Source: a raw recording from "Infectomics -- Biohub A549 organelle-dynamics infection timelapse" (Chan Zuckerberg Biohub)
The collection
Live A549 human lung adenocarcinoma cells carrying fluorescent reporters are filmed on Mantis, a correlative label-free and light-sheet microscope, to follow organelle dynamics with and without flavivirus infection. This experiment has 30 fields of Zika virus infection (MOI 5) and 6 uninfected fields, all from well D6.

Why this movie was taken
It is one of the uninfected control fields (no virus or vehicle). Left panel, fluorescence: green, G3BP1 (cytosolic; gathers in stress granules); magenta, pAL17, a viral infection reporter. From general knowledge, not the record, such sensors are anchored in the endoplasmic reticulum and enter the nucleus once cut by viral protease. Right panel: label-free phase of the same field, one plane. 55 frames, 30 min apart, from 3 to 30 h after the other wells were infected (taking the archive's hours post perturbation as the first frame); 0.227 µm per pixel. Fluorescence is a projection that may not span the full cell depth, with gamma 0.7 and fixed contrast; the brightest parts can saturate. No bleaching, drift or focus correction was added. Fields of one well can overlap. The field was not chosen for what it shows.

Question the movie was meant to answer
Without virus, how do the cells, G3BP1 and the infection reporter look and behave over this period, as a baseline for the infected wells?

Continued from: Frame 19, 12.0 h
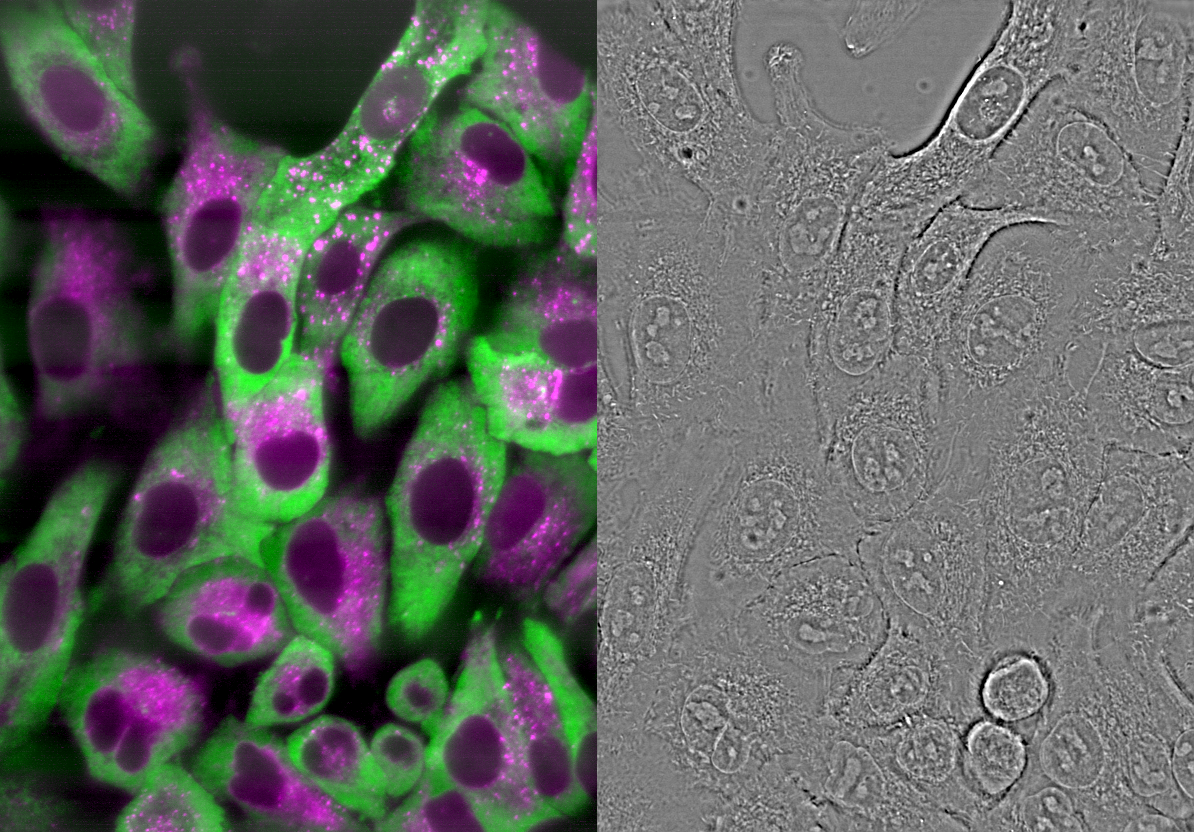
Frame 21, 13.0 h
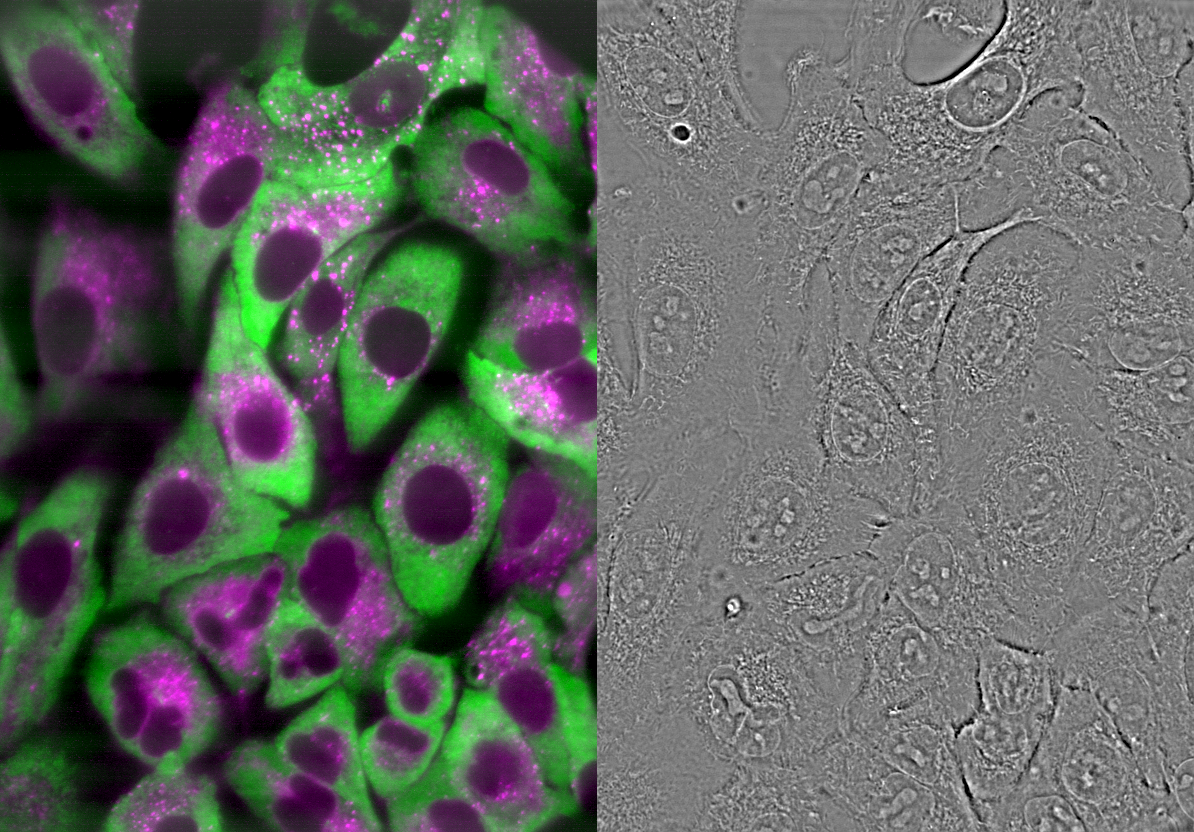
The arching cell turns from a narrow bridge into a broad flat plate, and the cells behind follow. Its foot fans out by 12.5 h. By 13.0 h its puncta are scattered through the plate, and new cell material divides the remaining gap, leaving a smooth-edged hole above it that suggests tension. The left front cell moves up against it with its pAL17 pool leading, its nuclear notch gone by 12.5 h. The other front cell then extends a long process along it, while pAL17 spreads around its nucleus without clearly entering.

The slender cell draws back and narrows, leaving a thin strand and an opening beside the arching cell, probably as contraction overcomes adhesion.

The newest daughters lose their rounded phase contrast by 12.5 h and spread as their nuclei enlarge. In the earliest pair, one nucleus now looks bent and continuous in phase, so its "separate" body is more likely a lobe than a micronucleus. pAL17 gathers in the nuclear folds. G3BP1 remains diffuse.

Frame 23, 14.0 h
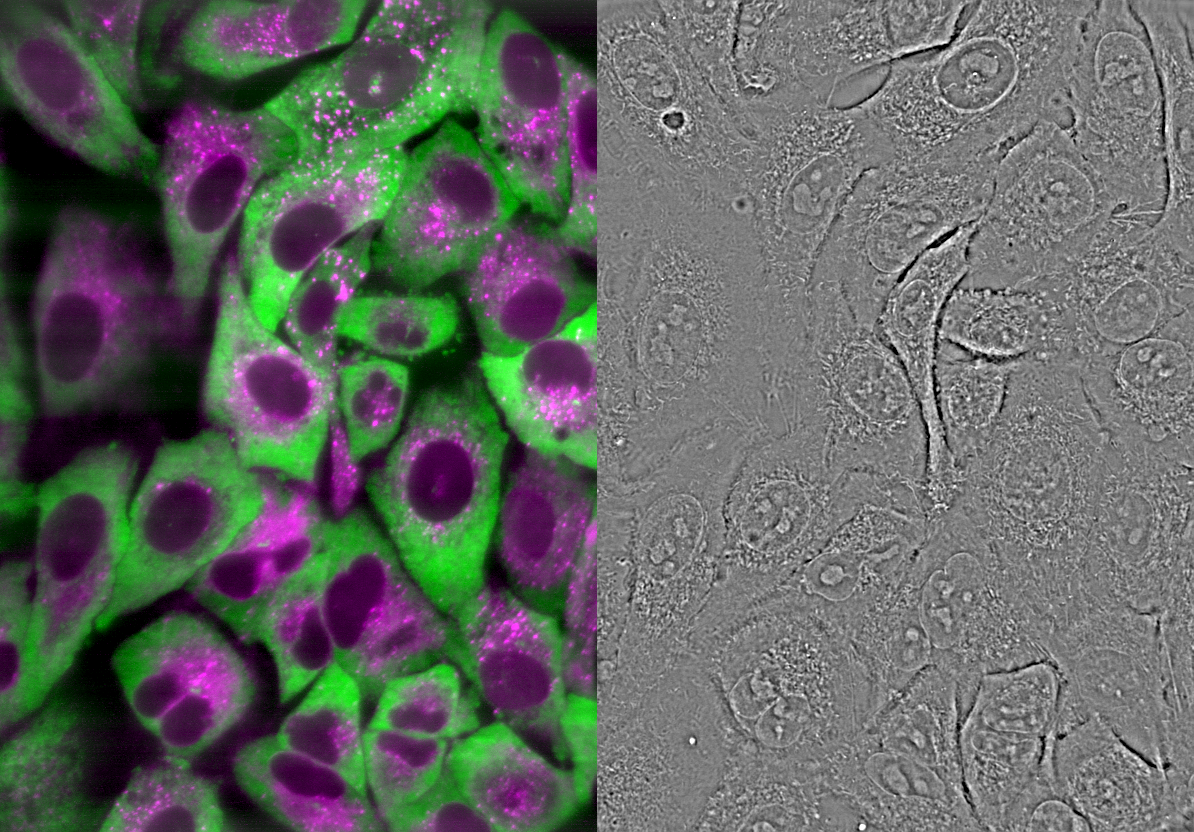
Another G3BP1-rich cell, beside the narrow puncta-rich cell, divides within an hour. Flat at 13.0 h, it is round at 13.5 h, with a dark bar across its G3BP1 that is probably a metaphase plate excluding cytosolic protein. By 14.0 h two daughters lie on either side of the bar's plane and are flattening, each with small, irregular nuclear zones as expected when envelopes re-form around chromosomes.

Rounding leaves beads of G3BP1-containing cytoplasm in the vacated footprint, and some remain at the daughters' edges. They are probably remnants on retraction fibres or small blebs rather than stress granules, as G3BP1 stays smooth within the cell.

The narrow neighbour stretches into a long process with pAL17 packed in its tip, probably using the freed space. The hole above the arching cell shrinks to a small lens as cytoplasm advances from the opposite side.

The previous daughter pair keeps spreading, and interphase nuclei show no sustained pAL17 gain.

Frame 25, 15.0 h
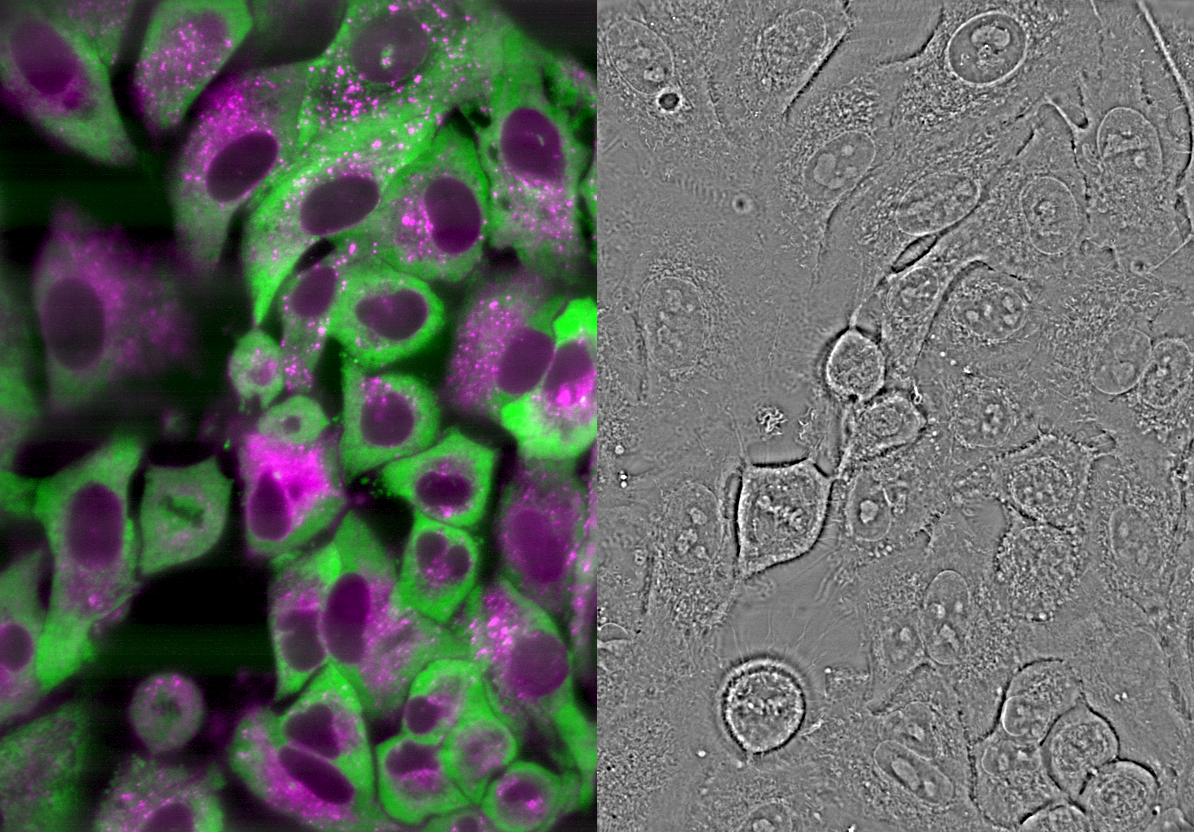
Cell division now dominates the sheet: three cells complete it within the hour and two more are in mitosis. The large-nucleus cell below the 14.0 h daughters and another near the lower edge, both flat at 14.0 h, round by 14.5 h with bars excluding G3BP1, probably metaphase plates. Each is a daughter pair by 15.0 h. A cell beside the narrow puncta-rich one loses its nuclear outline while still angular, then yields two small round daughters. Shared cell-cycle timing or chance could explain this cluster.

At 15.0 h, a fourth cell shows a dark plate before rounding fully, whereas the cell with a deeply lobed or double nucleus is already spherical. Whether that one divides in two will be informative.

Mitotic pAL17 spreads through the cell centre, but re-forming nuclei exclude it again. G3BP1 dims in some rounded cells, probably through height sampling, without clear granules. Rounding opens gaps, although the narrow cell withdraws its long process. The 14.0 h daughters regain smoother, larger nuclei.

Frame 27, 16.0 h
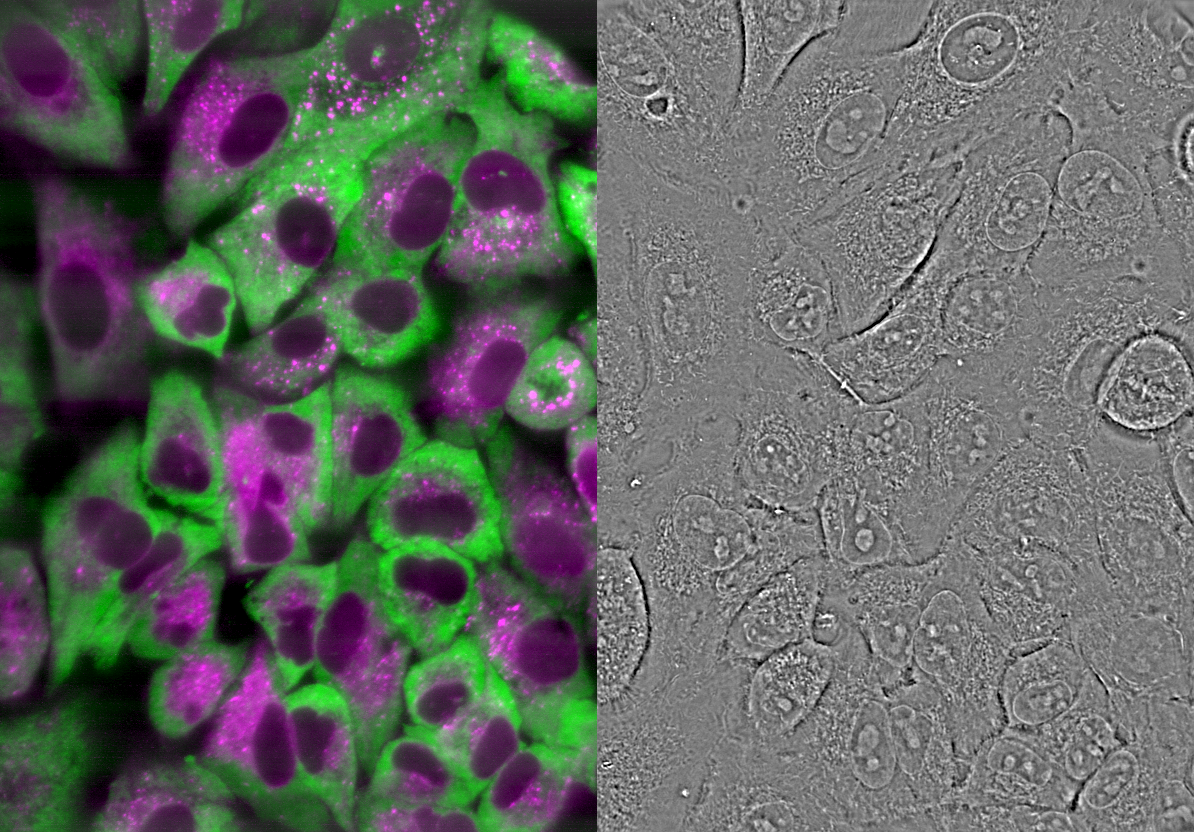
The lobed-nucleus cell divides in two, so its nuclear shape did not prevent an apparently bipolar division, although equal chromosome segregation remains unproven. Its rounded daughters are visible in phase by 15.5 h and flatten by 16.0 h. The plate-bearing angular cell also becomes a pair by 15.5 h, without a fully spherical stage being captured. Together these daughters refill much of the lower gap.

Mitosis continues at the right margin: a G3BP1-rich cell still flat at 15.5 h is round at 16.0 h, with pAL17 puncta ringing a zone without G3BP1. Chromosomes and spindle probably exclude these membrane-associated bodies. A left-edge cell also rounds and loses its clear nuclear outline.

Nuclei in the pair below the 14.0 h daughters enlarge quickly by 15.5 h; one apparent double profile becomes a single bean, favouring temporary lobing. A pAL17-rich cell keeps a small separate nuclear profile, perhaps a micronucleus or lobe. G3BP1 still forms no clear granules, and re-formed nuclei exclude pAL17.

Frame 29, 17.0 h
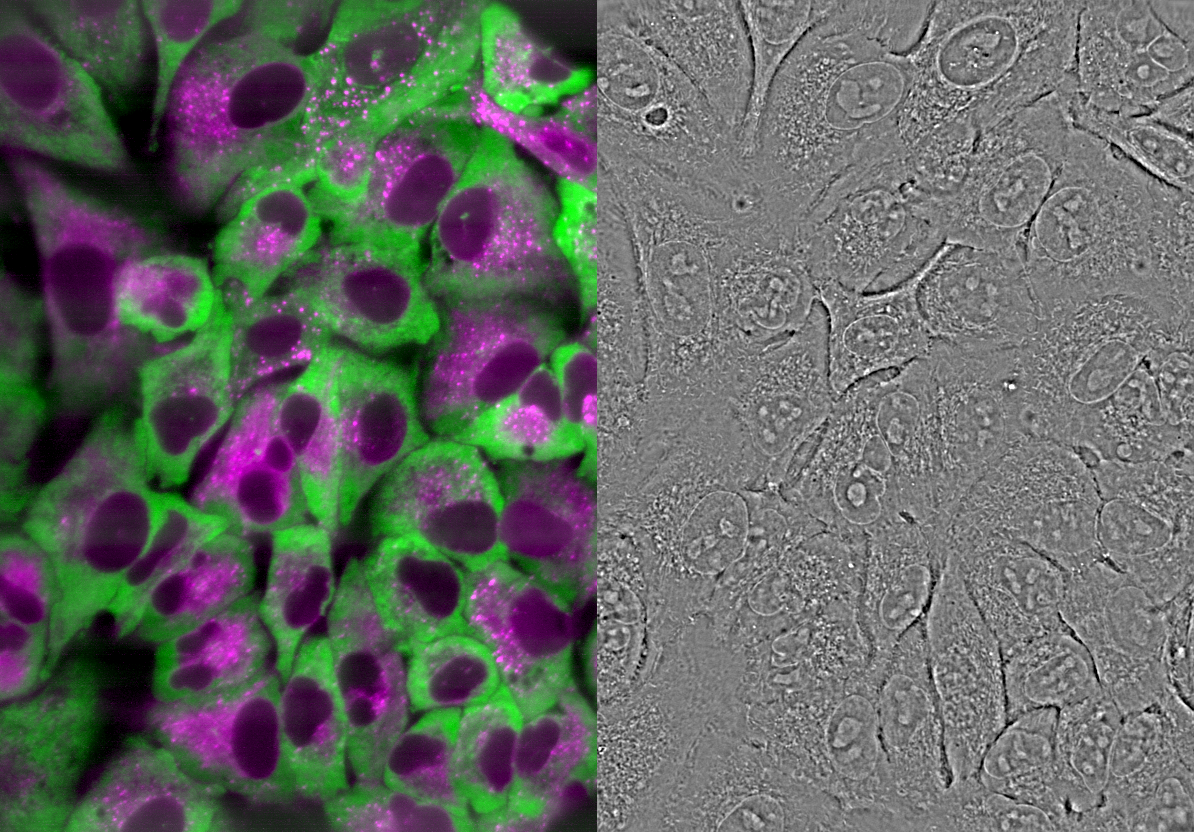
The division wave continues, and both cells rounding at 16.0 h turn out to have been in mitosis. By 16.5 h the right-margin cell is two small daughters; by 17.0 h they are flattening, and the lower one packs pAL17 puncta beside its nucleus, probably an organelle cluster around the centrosome. The left-edge cell is knobbly in phase at 16.5 h, probably from cytokinetic blebbing, then shows two nuclei. A third cell, spread with scattered puncta above the narrow cell at 16.0 h, is an oval, dim-G3BP1 body at 16.5 h and is flattening again by 17.0 h, with two separate pAL17 pools suggesting daughters, though only one nucleus is clear. Near the arching cell, a rounded cell half in view at the margin at 16.0-16.5 h gives way to a pAL17-rich cell that crawls into the sheet by 17.0 h, possibly its daughter.

The pAL17-rich cell with the small nuclear profile, a daughter of the 10.0 h division, now shows that profile rounder and distinct, favouring a micronucleus over a lobe. The compact cell with a lobed nucleus contracts against its large neighbour, but phase still shows its nuclear outline, so mitosis is unproven. Re-formed nuclei exclude pAL17, and G3BP1 forms no clear granules.

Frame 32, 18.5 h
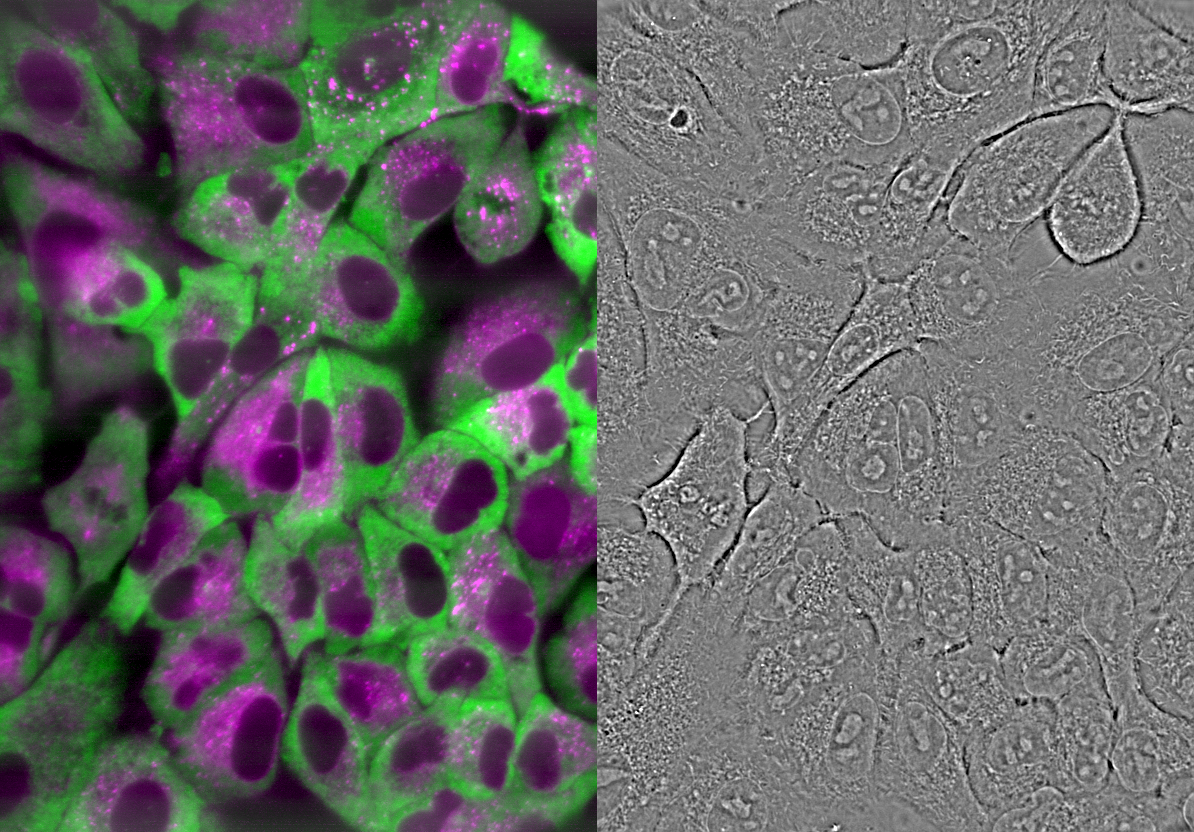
Division continues without stress. The slender spread cell near the lower edge completes mitosis between frames: by 17.5 h it is two phase-bright spheres with dim G3BP1, and by 18.0 h both have flattened. The suspected daughters above the narrow cell are confirmed, since a second nucleus appears within the second pAL17 pool.

A large upper-right cell shows a nuclear indentation by 17.5 h, and pAL17 puncta crowd over the nucleus at 18.0 h. By 18.5 h it has shrunk into a teardrop tethered to its neighbours, with puncta around a dark bar, probably chromosomes in prometaphase or metaphase. On the left, a flat cell with an intact nucleus at 18.0 h is retracted and angular, without a clear nuclear outline, probably following it.

The pAL17-rich cell's small nuclear profile enlarges and elongates, so a lobe or unequal second nucleus now fits better than a micronucleus. The compact cell keeps its lobed nucleus, so its contraction was not mitosis. G3BP1 forms no clear granules, and re-formed nuclei exclude pAL17.

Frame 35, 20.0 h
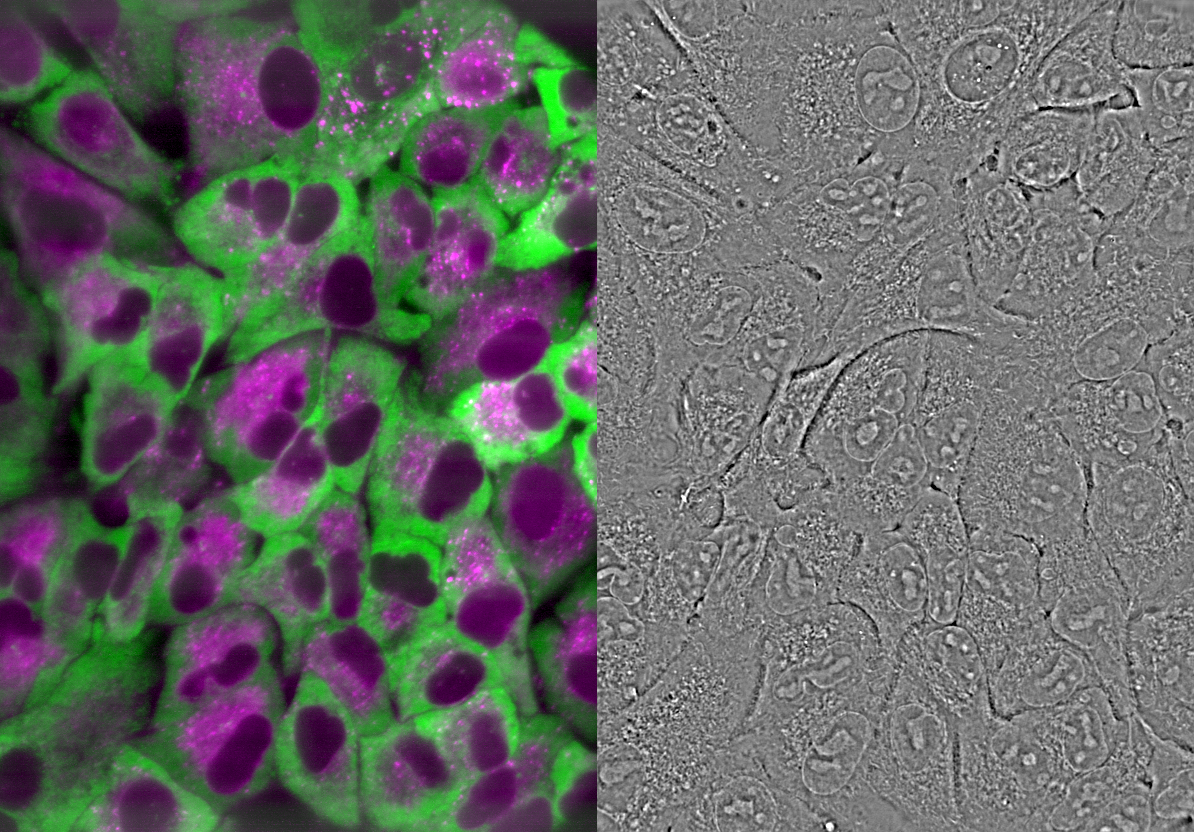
Three more cells divide, one of them beside the teardrop cell, so four young daughters now fill its part of the sheet. The teardrop is two cells by 19.0 h, confirming that its dark bar was chromosomes. Its flat neighbour has by then shrunk around a bar of its own, forms two phase-bright spheres by 19.5 h, and both are spreading by 20.0 h. Their near-synchrony could reflect shared ancestry or chance. The angular left cell also divides by 19.0 h, while the upper-left cell retracts then and is a pair by 19.5 h.

The new nuclei are small and folded, with pAL17 puncta in or over the creases. Some appear hazy with pAL17, but thick rounded cytoplasm or incomplete import recovery could explain this without cleavage.

A G3BP1-rich cell extends a lobe into the shrinking gap beside the daughters, while the narrow cell slides away, its nucleus moving toward the lower left. G3BP1 forms no clear granules.

